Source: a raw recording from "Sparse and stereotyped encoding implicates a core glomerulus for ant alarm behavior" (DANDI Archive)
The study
The authors image odour-evoked calcium signals in the antennal lobe, the brain's first smell centre, of living clonal raider ants (Ooceraea biroi). They ask how alarm pheromones are represented across its glomeruli and how alike this is between individuals.

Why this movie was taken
It is one of many recordings, across ants, of alarm pheromones, general odorants or paraffin oil (negative control); it was not chosen for what it shows. A worker, 97-104 days into adulthood, receives 3% 4-methyl-3-heptanol, an alarm pheromone, from 2.3 to 7.3 s. GCaMP6s in olfactory sensory neuron axons brightens as calcium rises. Right antennal lobe; up is lateral, right anterior, though the picture may be rotated or mirrored. Left panel: fluorescence, dim planes brightened, fixed contrast. Right panel: largest dF/F among planes against the first two volumes, black 0% or less to white +150%; falls are not shown, and movement or depth drift can cause speckle, patches or bright edges. Maximum projection of 8 of 33 planes (35-140 µm deep, 15 µm apart), so depth is lost. Sideways movement was corrected per plane; bleaching was not. 40 volumes, about 1.2 s apart, 0-47.18 s; 0.385 µm per pixel.

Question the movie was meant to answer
Does calcium in the antennal lobe change around the odour period, and if so where, when and for how long?

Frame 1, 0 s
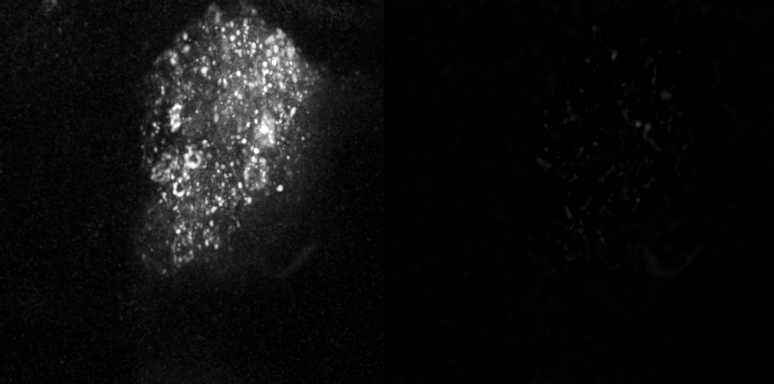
The antennal lobe is at rest, 2.3 s before the alarm pheromone arrives. Olfactory sensory neurons in the antenna send their axons here, and the axon terminals carry GCaMP6s, so this movie reports input to the lobe rather than the output of its projection neurons. In insects generally, axons sharing an odorant receptor converge on one glomerulus, where they synapse with projection and local neurons; clonal raider ants have about 500 glomeruli. An odour binding its receptors should depolarise those neurons, and spikes reaching the terminals would open calcium channels, brightening particular glomeruli.

The labelled axons fill a compact lobe with a sharp border against largely unlabelled surroundings. Several ring-like outlines, mostly in its medial half, are probably glomeruli with terminals concentrated at their rims, as in other Hymenoptera. The many bright puncta may be axonal swellings or accumulated indicator; their brightness alone does not show activity, because resting fluorescence also reflects how much GCaMP is present.

The dF/F map holds only faint scattered flecks, with no whole glomerulus lit. This volume is part of its own baseline, so near-zero change is expected, and the flecks are best read as noise or slight motion. The test is whether 4-methyl-3-heptanol recruits few glomeruli or many, and for how long.

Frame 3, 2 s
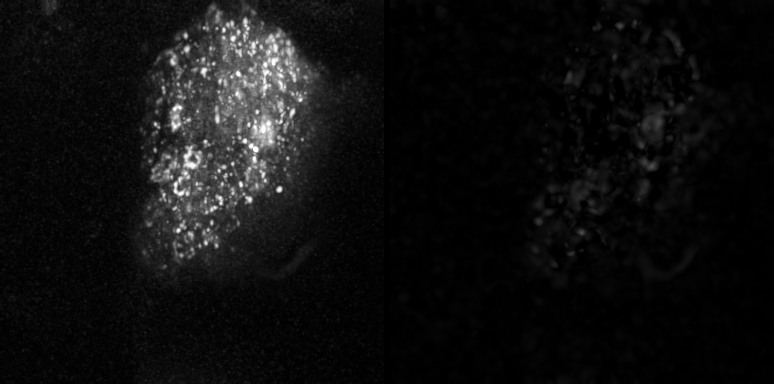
The alarm pheromone is only just due at the antenna: this third volume begins at about 2.4 s, close to the 2.3 s odour onset, and the sensory axons show no clear response yet. Faint patches now appear across the lobe in the dF/F map. A few are about the size of a glomerulus, including one over the brightest resting glomerulus and others near the ring-shaped ones, but the strongest reach only about +30%, far below the +150% ceiling.

These could be the first calcium entering terminals as receptor neurons begin to fire. Tissue movement is more likely, because it had begun before the odour: at 1 s a second punctum came into view beside an established one at the lobe's anterior-medial margin and the curved structure outside the lobe thinned, and both changes had reversed by 2 s. The ring-shaped glomerulus medial to the brightest one has also become less distinct, and curved bright slivers line the lobe's edge. This is the first volume outside its own baseline too, so noise and drift show more fully. If axons are being recruited, the same glomeruli should brighten further in the next volumes, whereas movement should give patches that shift or vanish.

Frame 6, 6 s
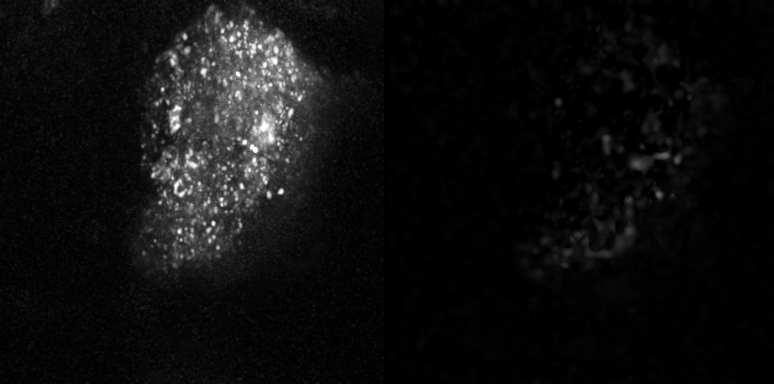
The sensory axons have now had nearly 4 s of alarm pheromone, yet no glomerulus shows a response that clearly stands apart from tissue movement. The early patch over the brightest resting glomerulus weakened rather than growing, and other patches came and went between volumes, which favours movement or noise over recruitment at onset.

The best candidate lies just medial to that brightest glomerulus, where a patch extending into a thin streak appears within one volume, at about +40%. It is not a growing response: a small spot seen from 2 to 5 s lay some 6 µm further anterior and has now gone. Calcium could have entered a few terminals, but the patch sits by a ring-shaped glomerulus whose outline is lost in the same volume, and a curved band appears near the medial end of the lobe. The second punctum at the anterior-medial margin, seen at 1 s before the odour, is back as well, and the faint curved structure outside the lobe has disappeared. The tissue has therefore probably shifted in depth, which sideways correction cannot undo. Broad, strong activation is not visible so far; a weak, sparse response remains possible.

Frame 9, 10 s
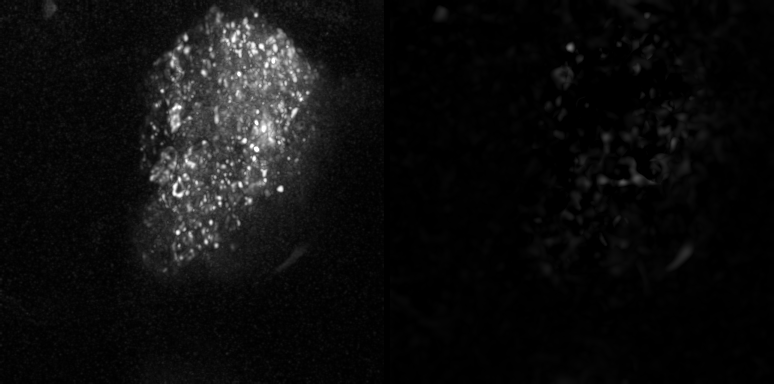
The alarm pheromone ended at 7.3 s without driving a sustained calcium rise that stands out in the sensory axon terminals. The candidate medial to the brightest glomerulus was lost in the volume starting as the odour ended, and a curved patch appeared farther medially, then faded in turn. GCaMP6s usually decays over a second or more, so a true response should have dimmed in place. This weakens the candidate noted at 6 s.

By 10 s only a thin streak, scattered flecks and a small ring near the lobe's posterior-lateral edge remain. The ring is about glomerulus-sized and could be late calcium entry, but it is weak. The curved structure outside the lobe has also returned and brightens in dF/F, which points to tissue shifting in depth. One small elongated spot in the central lobe stays in place across these volumes, fading slightly; it could be weak activity in a few axons or a lasting focus change.

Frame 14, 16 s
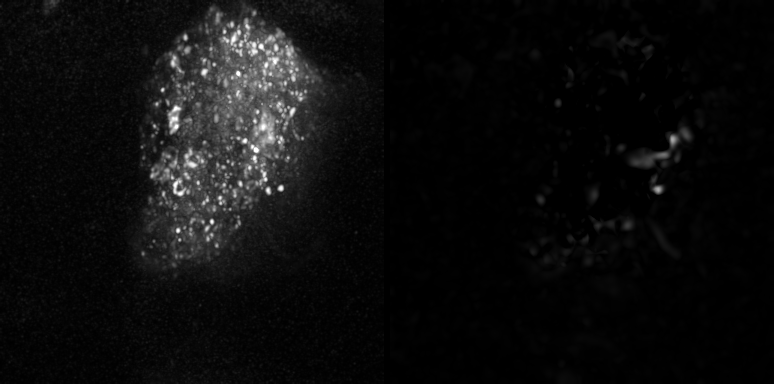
Nearly 9 s after the alarm pheromone ended, the sensory axons still show no clear odour-locked response, and the strongest signals now are more likely moving tissue than late calcium entry. From 11 to 13 s, a small spot beside the brightest resting glomerulus stayed in place, with faint curved bands around it. It weakened at 15 s, when the strongest dF/F so far, about +80%, belonged to the second punctum at the lobe's anterior-medial margin, and a spot on the posterior-lateral edge flashed for that volume. At 16 s the small spot returned, joined to an elongated patch just medial to that glomerulus, close in place and shape to the 6 s candidate. Receptor neurons can fire after an odour ends, but slow clearance of calcium should not fade and then rebound like this.

The second punctum was already visible at 1 s, before the odour, and again at 6 s, so it is better read as coming into focus than as newly active. The curved structure outside the lobe is lost at 16 s, just as it was when the 6 s candidate appeared, and medial puncta thinned out. These changes fit a depth shift that brings the same tissue back into view. The weak posterior-lateral ring from 10 s also broke up, so it probably was not sustained glomerular activity.

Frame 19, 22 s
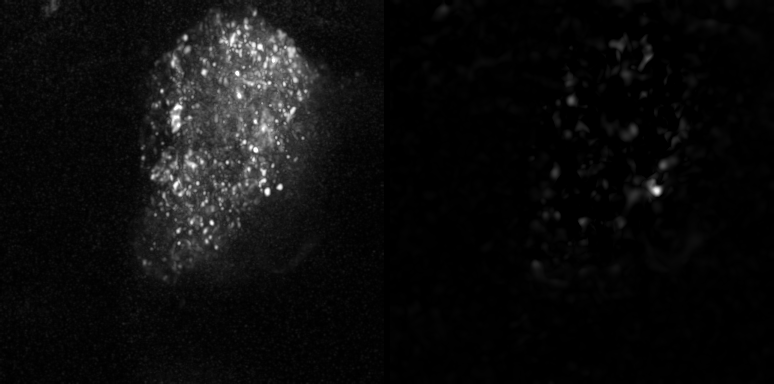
The sensory axons remain without a recognisable odour response about 15 s after the alarm pheromone ended. The patch medial to the brightest resting glomerulus was gone one volume after 16 s, reappeared as fragments and then thin curved bands, and was lost by 21 s. A glomerulus clearing calcium should keep its shape while dimming, so this further weakens the 6 s candidate.

The strongest dF/F spot belongs to the second punctum at the lobe's anterior-medial margin. It is strong at 17 s, almost vanishes from the map at 19 s and returns brightest at 22 s, at about +100%, while the punctum itself dims at 19 s without disappearing. Spontaneous firing in a few axons could flicker like this, but the curved structure outside the lobe also comes and goes, so the tissue is probably moving in depth repeatedly.

One small posterior spot behaves differently. Absent at 17 s, it appears at 18 s, peaks near +50% at 19 s and still holds about +40% at 22 s in the same place. A quick rise and slow fall at one spot is what calcium in a few terminals would give, although a focus change could last as long. It began about 11 s after the odour ended, so its timing does not tie it to the odour.

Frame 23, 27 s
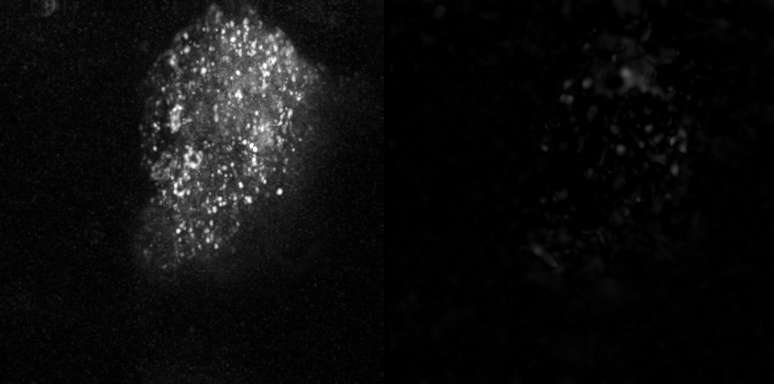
Most sensory axons still show no odour-locked calcium rise, but a new, broader signal has appeared in the lateral lobe, about 16 s after the alarm pheromone ended. From 23 s a diffuse patch spreads there, strengthens by 25 s and remains at 27 s around a rounded dark gap. Unlike the earlier flecks it keeps its place for four volumes, so late or spontaneous firing in a group of axons is possible.

Tissue shifting in depth is probably the better explanation. At 25 s the medial end of the lobe and a spot beyond its lateral border brighten too, and the curved structure outside the lobe is strongest at 23 s, then lost. Between 25 and 27 s puncta across the lobe rearrange together, and a ring-like glomerulus in the medial half sharpens, as if the lobe had settled at a different depth. The lateral patch was already growing before that step, so it may reflect a slower drift.

The anterior-medial punctum had nearly gone at 23 s, returned at 25 s and was lost again in the same step. The posterior spot held about +40% to 25 s, then dimmed by half and changed shape as the puncta rearranged, which weakens it as steady local activity.

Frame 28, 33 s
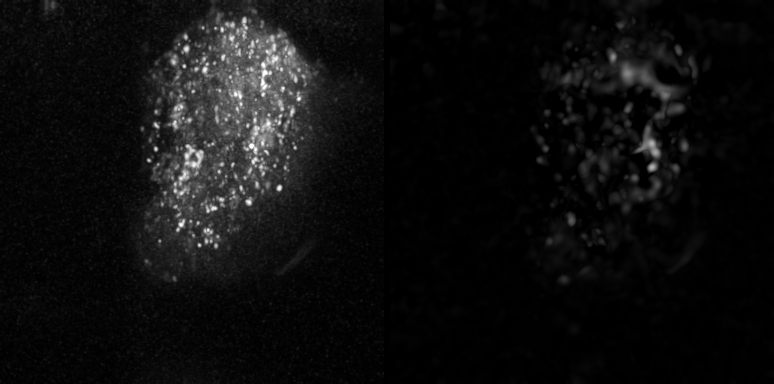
The sensory axons now show the broadest dF/F rise so far, but it comes about 25 s after the alarm pheromone ended, so it is hard to read as a response to it. The lateral patch has lasted since 23 s and widened. Its small rounded gap lost its outline from 28 s and partly filled, while a larger black gap beside it, toward the anterior edge, became outlined. Sustained firing could hold calcium up this long, but rises hugging a region without any rise suit slow depth drift better. The arrangement of puncta that appeared at 27 s has also persisted, with the medial ring-like glomerulus still sharp, so the lobe has not returned to its baseline position.

Near the 6 s candidate, medial to the brightest resting glomerulus, scattered spots gathered into an elongated patch at 30 s. At 33 s this became the strongest signal, a sharp, pointed streak rather than a glomerulus. Weaker curved patches rose farther medially and posteriorly in the same volume. The curved structure outside the lobe had reappeared at 28 s, faded, and is clear again now. Together these favour another depth shift, although spontaneous activity in some axons cannot be excluded.

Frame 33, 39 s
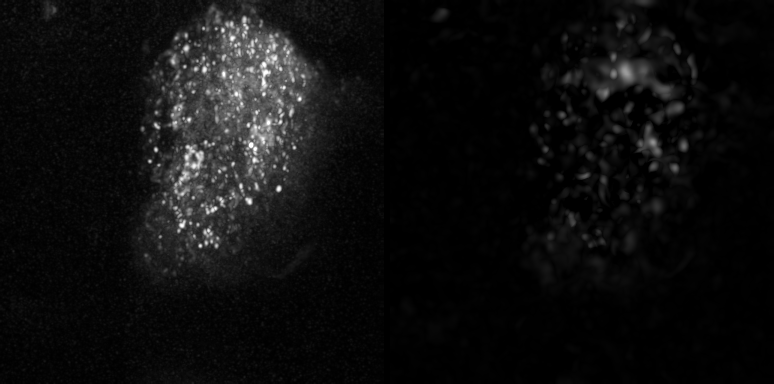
The sensory axons have not recovered from any recognisable odour response; about 32 s after the alarm pheromone ended, the lobe seems to have settled into a slightly different position. The sharp streak medial to the brightest resting glomerulus nearly disappeared within one volume, at 34 s, then returned dimmer and spiky at 35 s and stayed. GCaMP6s probably would not clear and refill terminals in so nearly the same shape, so tissue leaving and re-entering the focal planes fits better than a burst of firing.

The lateral patch has now lasted about 16 s. It dimmed at 34 s too, and from 35 s two compact spots beside it switched on and held. Many small spots across the lobe likewise keep their places from 35 to 39 s, as a lasting offset from the baseline would produce. The anterior gap is less sharply outlined by 39 s, while the curved structure outside the lobe vanishes at 38 s and returns, so some movement continues. Sustained spontaneous firing in the lateral axons remains possible.

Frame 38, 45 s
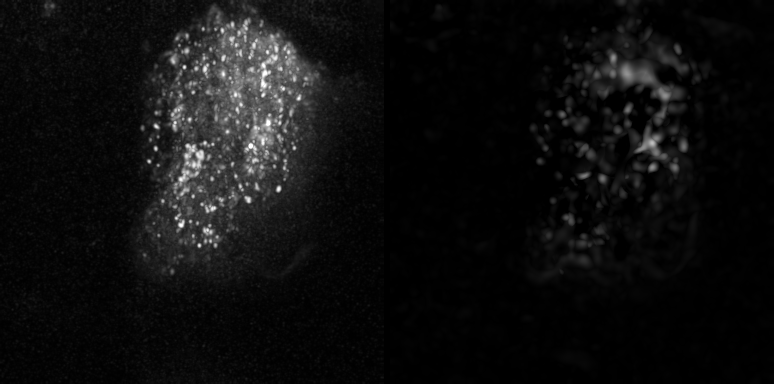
The sensory axons still show no recognisable odour response nearly 38 s after the alarm pheromone ended, and the lobe is still moving. Medial to the brightest resting glomerulus, the dF/F streak dims at 41 s, sharpens into a pointed shape at 42 s, breaks into spots at 44 s and is pointed again at 45 s. It thus alternates from one volume to the next, between about +80% and +35%, and nearly the same pointed shape returns each time. Terminals firing in bursts could flicker, but GCaMP6s calcium signals should rise and decay within a fixed glomerular outline. Tissue crossing the focal planes, probably rhythmically, fits better, especially as the curved structure outside the lobe is lost at 40 s, returns, and is lost again at 44 s.

The lateral patch, by contrast, has held its place for about 22 s with little change in strength, and many small spots persist too. A lasting offset from the baseline position probably explains both, although sustained spontaneous firing in the lateral axons cannot be ruled out.

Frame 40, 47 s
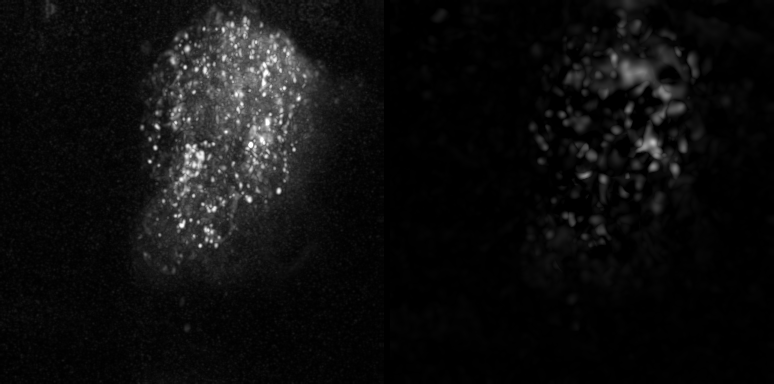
The recording ends about 40 s after the alarm pheromone without a recognisable odour-locked response in the sensory axon terminals. Medial to the brightest resting glomerulus, the pointed streak breaks into spots at 46 s and regains almost the same shape at 47 s, continuing its volume-by-volume alternation. Terminals could fire again, but clearing and refilling so exactly within about 2 s is less likely than tissue leaving and re-entering focus, perhaps rhythmically. In the same volumes the curved structure outside the lobe is faint, while the medial ring-like glomerulus stays sharp, so the movement is not equally visible everywhere in the lobe.

The lateral patch persists to the end, about 24 s after it appeared, so either a lasting depth offset or sustained spontaneous firing remains possible.

Overall, calcium shows no clear rise tied to the odour period, and the strongest dF/F changes came late and mostly tracked movement. That does not show the ant failed to detect 4-methyl-3-heptanol: a weak, sparse response could be hidden by movement, or lie in the 25 planes not shown.

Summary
Olfactory sensory neurons carry odour signals from the antenna to glomeruli in the antennal lobe. When they fire, calcium should enter their terminals and brighten GCaMP6s, so this movie reports the lobe's input. At 0 s the axons filled a compact lobe with many bright puncta and several ring-like glomeruli. During 4-methyl-3-heptanol (2.3-7.3 s), weak patches came and went. The best candidate, medial to the brightest resting glomerulus at 6 s (about +40%), was lost as the odour ended and came back in similar form at 16 s. An anterior-medial punctum came in and out of view at 1 s, before the odour, and again at 6, 11, 15-22 and 25 s. A small posterior spot rose at 18-19 s and faded after 25 s. From 23 s a diffuse lateral patch appeared and lasted to 47 s. Between 25 and 27 s puncta rearranged across the lobe and a medial ring-like glomerulus sharpened and stayed sharp, as if the lobe had settled at a new depth. From 30 s a patch near the 6 s candidate sharpened into a streak, which after 42 s broke up and re-formed in alternate volumes. Depth movement probably caused most of these changes.

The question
The movie answers partly. It shows no broad, strong, sustained calcium rise during the odour or just after it: the volumes from 2 to 10 s hold only weak, shifting patches, none above about +50%. Larger dF/F changes came later: the flickering punctum (up to about +100% at 22 s), the lateral patch (23-47 s) and the medial streak (30-47 s). Their delay, shape or flicker fits movement better than an odour response, although sustained firing in the lateral axons remains possible. In a second trial of the same odour in this ant, a patch at nearly the same place as the 6 s candidate became far stronger at 10-15 s, but it also returned at about 27-33 and 46 s, so it recurs without being tied to the odour. In another ant given isopropanol, a ring-shaped glomerulus brightened within the odour period and held its outline for over 20 s, so this kind of display can show a response. A weak or sparse response cannot be excluded here, because movement overlaps both the baseline and the odour period, only 8 of 33 planes are shown, and falls in calcium are invisible. One trial also cannot show what this ant's receptors detect; in behavioural tests 4-methyl-3-heptanol alone triggers alarm in this species (PMC9941220).

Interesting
1. The lateral patch kept its place for about 24 s, starting about 16 s after the odour ended. It could be late or spontaneous firing in a group of axons, but depth drift is more likely (low confidence in firing). Aligning all 33 planes in depth, adding a calcium-insensitive marker and repeating with paraffin oil would separate these.

2. A curved structure outside the lobe faded and returned repeatedly, starting before the odour. It is probably moving tissue, such as a trachea or sheath, displaced by muscle or haemolymph pumping (moderate confidence in movement, low in identity or cause). The alternation of the streak from volume to volume after 42 s suggests a rhythm too fast for 1.2 s sampling to resolve. Faster imaging with simultaneous video of the ant would test this, and odour versus paraffin trials would show whether the pheromone alters it.

3. Some glomeruli look ring-like, with bright puncta throughout the lobe. Terminals may concentrate at glomerular rims (fairly confident; honeybee sensory axons branch mainly in the outer part of glomeruli, PMC4148592), while the puncta could be axonal swellings or indicator accumulated with age (uncertain). Synaptic staining, electron microscopy and comparison with young workers could distinguish these.

